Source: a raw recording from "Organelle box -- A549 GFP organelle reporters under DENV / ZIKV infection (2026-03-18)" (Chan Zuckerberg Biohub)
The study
Live A549 human lung adenocarcinoma cells, each well carrying one GFP-tagged organelle marker, were imaged in 3D every 6 hours on a spinning-disk confocal in two uninfected wells, a Dengue virus well and a Zika virus well. With this marker there are 9 Zika, 9 Dengue and 18 uninfected fields.

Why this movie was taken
It is one field of Zika well D1 in a systematic collection for comparing organelles across conditions; it was not chosen for what it shows. Left panel: GFP-tagged MAP4, a marker for microtubules, as the archive's maximum projection, which may not span the cells' whole depth (gamma 0.7, fixed contrast, reduced in size; the brightest parts can saturate). Right panel: the same field in label-free phase, one plane, reconstructed from brightfield. There are only 4 frames, at 0, 6, 12 and 18 h after the first; filming began a few hours after virus was added, and the dose is not given. Scale 0.353 µm per pixel. No channel reports which cells are infected. Cells can move, divide or detach unseen between frames. Bleaching, drift and focus are uncorrected. Fields of one well may overlap and are not independent replicates.

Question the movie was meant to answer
Do the MAP4 pattern, cell shape or cell number change over 18 h in a Zika-exposed well, and would any change differ from that in uninfected wells?

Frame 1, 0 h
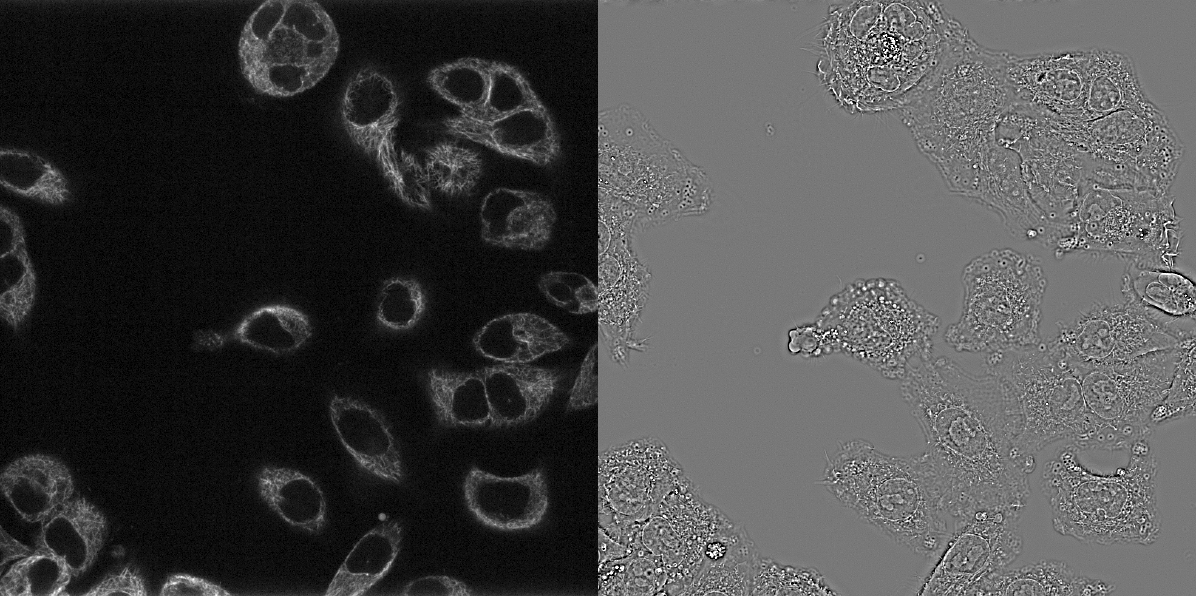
These A549 cells are epithelial-like lung carcinoma cells that spread in flat islands. MAP4 binds along and stabilises microtubules, the tracks that carry organelles and position the nucleus; mitotic cells rebuild them into a spindle. In other work on A549 cells, Zika replication vesicles cluster on one side of the nucleus at the microtubule-organizing centre, inside a microtubule cage (PMC13288479). The experiment asks whether such a change, or cell loss, develops here beyond what uninfected wells show.

At 0 h, already a few hours after virus addition, most cells keep an interphase network: MAP4-decorated filaments surround dark nuclei that exclude the marker and run into tapered extensions. In phase the cells spread well beyond the MAP4 signal, so the projection probably misses much of their thin periphery. One cell's filaments radiate from a small focus, perhaps its centrosome seen above or below the nucleus; I see no clear bipolar spindle. A few nuclei are indented by a MAP4-rich area. That could be an early viral site, but uninfected wells show similar notches at this time, so the normal centrosome–Golgi region explains them as well. The large round body at the top holds several nucleus-like voids, so it is either multinucleate or a tight cell cluster. A vesicle-filled cell near the centre carries a bleb-like protrusion; it may be stressed, though vesicle-filled, bead-edged cells also occur in uninfected wells. None of this identifies infection; it sets the baseline.

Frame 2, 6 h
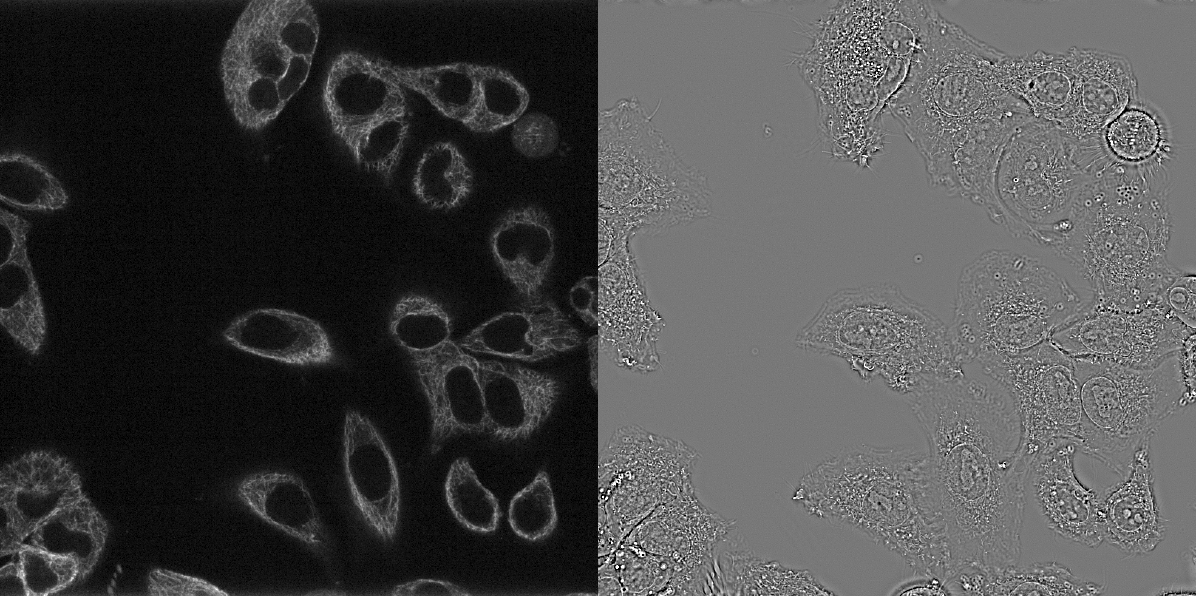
Over these 6 h the population behaves like growing, motile epithelial cells, without obvious loss or collapse of the microtubule network. The cup-shaped cell at the lower right has been replaced by two smaller, mirror-image cells, most likely daughters of a division between frames. The upper island's outer cell has rounded up to about 17 µm across, held by fine retraction fibres. Most of its MAP4 is diffuse, but a fibrous core about 8 µm wide is roughly 1.7 times brighter than the surrounding cytoplasm and no dark nucleus remains. The interphase array has therefore probably been dismantled and replaced by a spindle, although the two poles are not resolved.

The vesicle-filled central cell has spread and lost its bleb and most of its vesicles, while its perinuclear filament cage has stayed continuous. Its earlier state was therefore reversible, whether it was mild stress or respreading after a division. The large round body has also flattened, with several nuclear voids in what looks like shared cytoplasm, favouring a multinucleate cell.

Several nuclei are notched around MAP4-rich areas, and one notch holds a focus with radiating filaments. That fits a centrosome, but a viral replication site cannot be excluded. Nothing here is specific to Zika.

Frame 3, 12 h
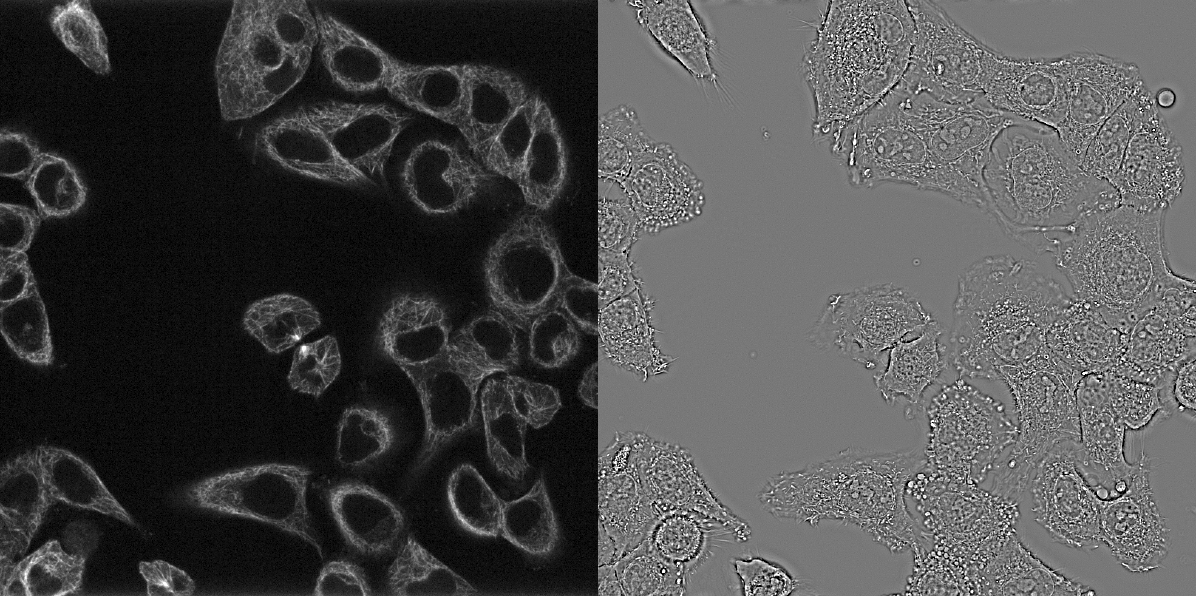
The population is still cycling. The central cell that was vesicle-filled at 0 h and had respread by 6 h has now given way to two small cells joined at a narrow neck, almost certainly its daughters in late cytokinesis, so its earlier state did not stop it dividing. MAP4 is concentrated on either side of a dark gap, as expected where bundled midzone microtubules flank the midbody. Filaments also radiate from a separate focus in the lower daughter, probably a centrosome rebuilding the interphase array.

The rounded cell beside the upper island is gone, and two slender cells now lie side by side there, as expected if it completed mitosis. Another rounded cell with retraction fibres has appeared at the lower left; its MAP4 is dim and even with no resolved spindle, so it may be entering mitosis. Below the centre, one elongated cell has apparently become two, and a single cell at the left edge has been replaced by a pair, by division or by a neighbour moving in. The beaded edges of these cells in phase could reflect respreading or stress, and uninfected cells bead too. A compact cell has also entered at the top left, so migration contributes to cell number.

One nuclear notch persists around MAP4-rich filaments, while a neighbour's seems to have smoothed out, so notching alone is a weak sign of infection. Zika has not visibly stopped division or collapsed the network in this field.

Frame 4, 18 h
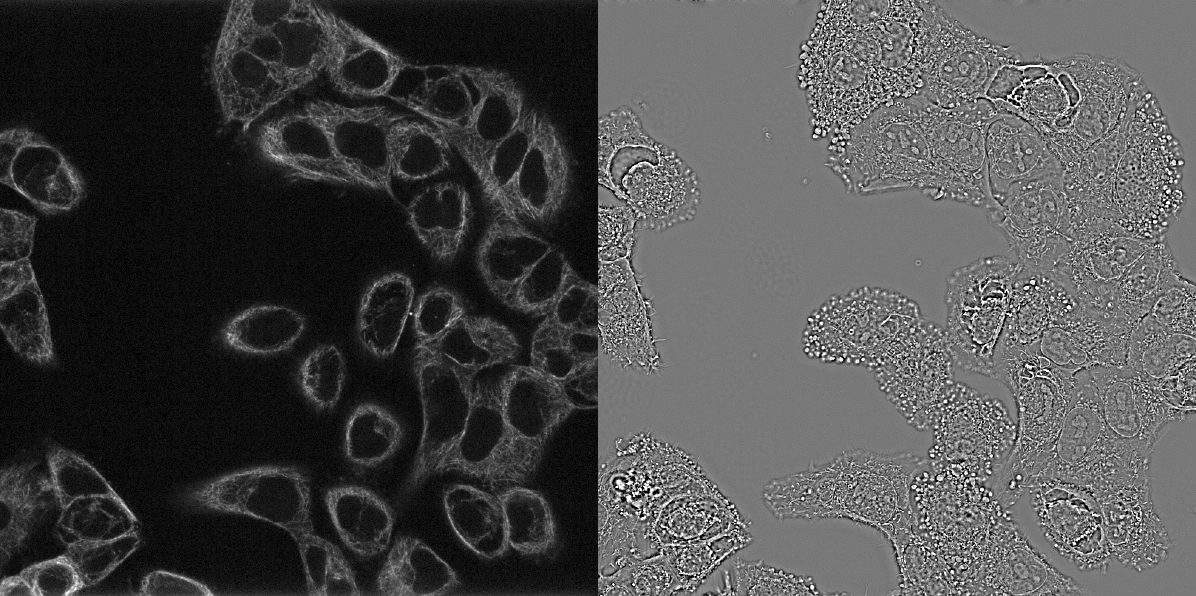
Several cells have developed large perinuclear vacuoles, the first clear change here that resembles a cytopathic effect. In the upper island, phase-smooth compartments surround one nucleus, matching voids that displace its MAP4 filaments; a left-edge cell has a large crescent-shaped one, and smaller ones lie in cells near the centre and at the lower right. I find no comparable vacuoles at 18 h in four uninfected fields from two wells, whereas another field of this Zika well has many. In other work, Zika causes ER-derived vacuolation that can lead to paraptosis-like death (PMC6971992), so a viral cause is plausible, but swollen endosomes or other stress could look similar and no marker shows that these cells are infected. Beaded margins have also become more prominent, including on the central daughters; uninfected cells bead too, so beads alone are a weaker sign.

Proliferation continues. The central daughters have lost their paired midzone foci and re-formed perinuclear microtubule cages, so they have probably finished abscission. The rounded lower-left cell has been replaced by two adjoining cells, which supports mitosis there. The deeply notched cell below the upper island has apparently become two, so its notch did not prevent division. Near the centre, one broad cell has apparently become two, with a MAP4 dot between them that may be a midbody remnant; one of the pair carries vacuoles, so vacuolation and recent division may coexist.

Microtubules persist around the vacuoles without general collapse. The compact cell at the top left is no longer in view and may have moved out or detached.

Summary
A549 cells use MAP4-decorated microtubules as tracks for organelles and to position the nucleus, then rebuild them into a spindle to divide. At 0 h, a few hours after virus addition, most cells had filament cages around MAP4-free nuclei. By 6 h a vesicle-filled cell had respread, one cell had probably divided into two mirror-image cells, and another had rounded up around a fibrous MAP4 core, probably a spindle. By 12 h two slender cells stood where that cell had been, and the formerly vesicle-filled cell was in late cytokinesis, with MAP4 concentrated on both sides of a dark gap. By 18 h that pair had rebuilt interphase cages, a cell rounded at 12 h had been replaced by two, and the islands were more crowded. Large phase-smooth vacuoles had also appeared in a minority of cells, bending filaments around them, and beaded margins had spread along free edges. Zika-induced ER swelling is a plausible cause, since it is known from other work (PMC6971992), but infection is not reported here. Microtubule networks persisted throughout.

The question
This movie, set beside other fields of the experiment, answers it partly. MAP4 filaments neither collapsed nor bundled across the population; their local rearrangements followed division or bent around vacuoles (18 h). Cell shape changed through spreading, rounding and division, then through vacuolation and beaded margins, clearest at 18 h. Cell number rose from roughly 28 to 40 cells in view, without clear death, although cells enter and leave the field. Growth, nuclear notches and beaded cells also occur in four uninfected fields from two wells, so these do not set the Zika well apart. Vacuolation does: no comparable vacuoles were found in those fields, while a second field of the same Zika well has them by 12 h. The share of cell area that is very dark in phase, a crude index of vacuole rims and other sharp edges, rose from about 14 to 32 per thousand over 18 h in both Zika fields but ended at about 14–17 in all four uninfected ones. This favours a difference of the Zika-exposed well, not proof of infection: there is one Zika well, its fields are not replicates, and infected cells are unmarked.

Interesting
1. Vacuoles appear in some cells while neighbours stay smooth, and the microtubules are displaced rather than lost. This could mean uneven infection, or swollen endosomes or ER from stress. I am confident of the vacuoles and of their absence from the uninfected fields examined, not of the cause. Test: stain viral envelope or NS3 with ER and endosome markers, and score all conditions blind.

2. Bead-like bodies line the free margins at 18 h, including on the daughters of the cell that was vesicle-filled at 0 h, respread by 6 h and divided by 12 h. The state therefore looks reversible and compatible with division. Beaded cells also occur in uninfected wells, so confidence in a cytopathic meaning is low; the beads could be blebs, retraction remnants or lipid-rich vesicles. Test: membrane, lipid-droplet and annexin V dyes, imaged every few minutes with uninfected controls.

3. The large upper cell keeps several nuclear voids from 0 to 18 h without visibly dividing. It may be a polyploid cell from failed cytokinesis that predates filming, since several voids were already there; fusion is less likely. An uninfected field holds a similar large round body with several voids, so the virus need not be involved. Confidence is moderate that it is multinucleate. Test: DNA and membrane labels, centrosome counts, and its frequency across wells.

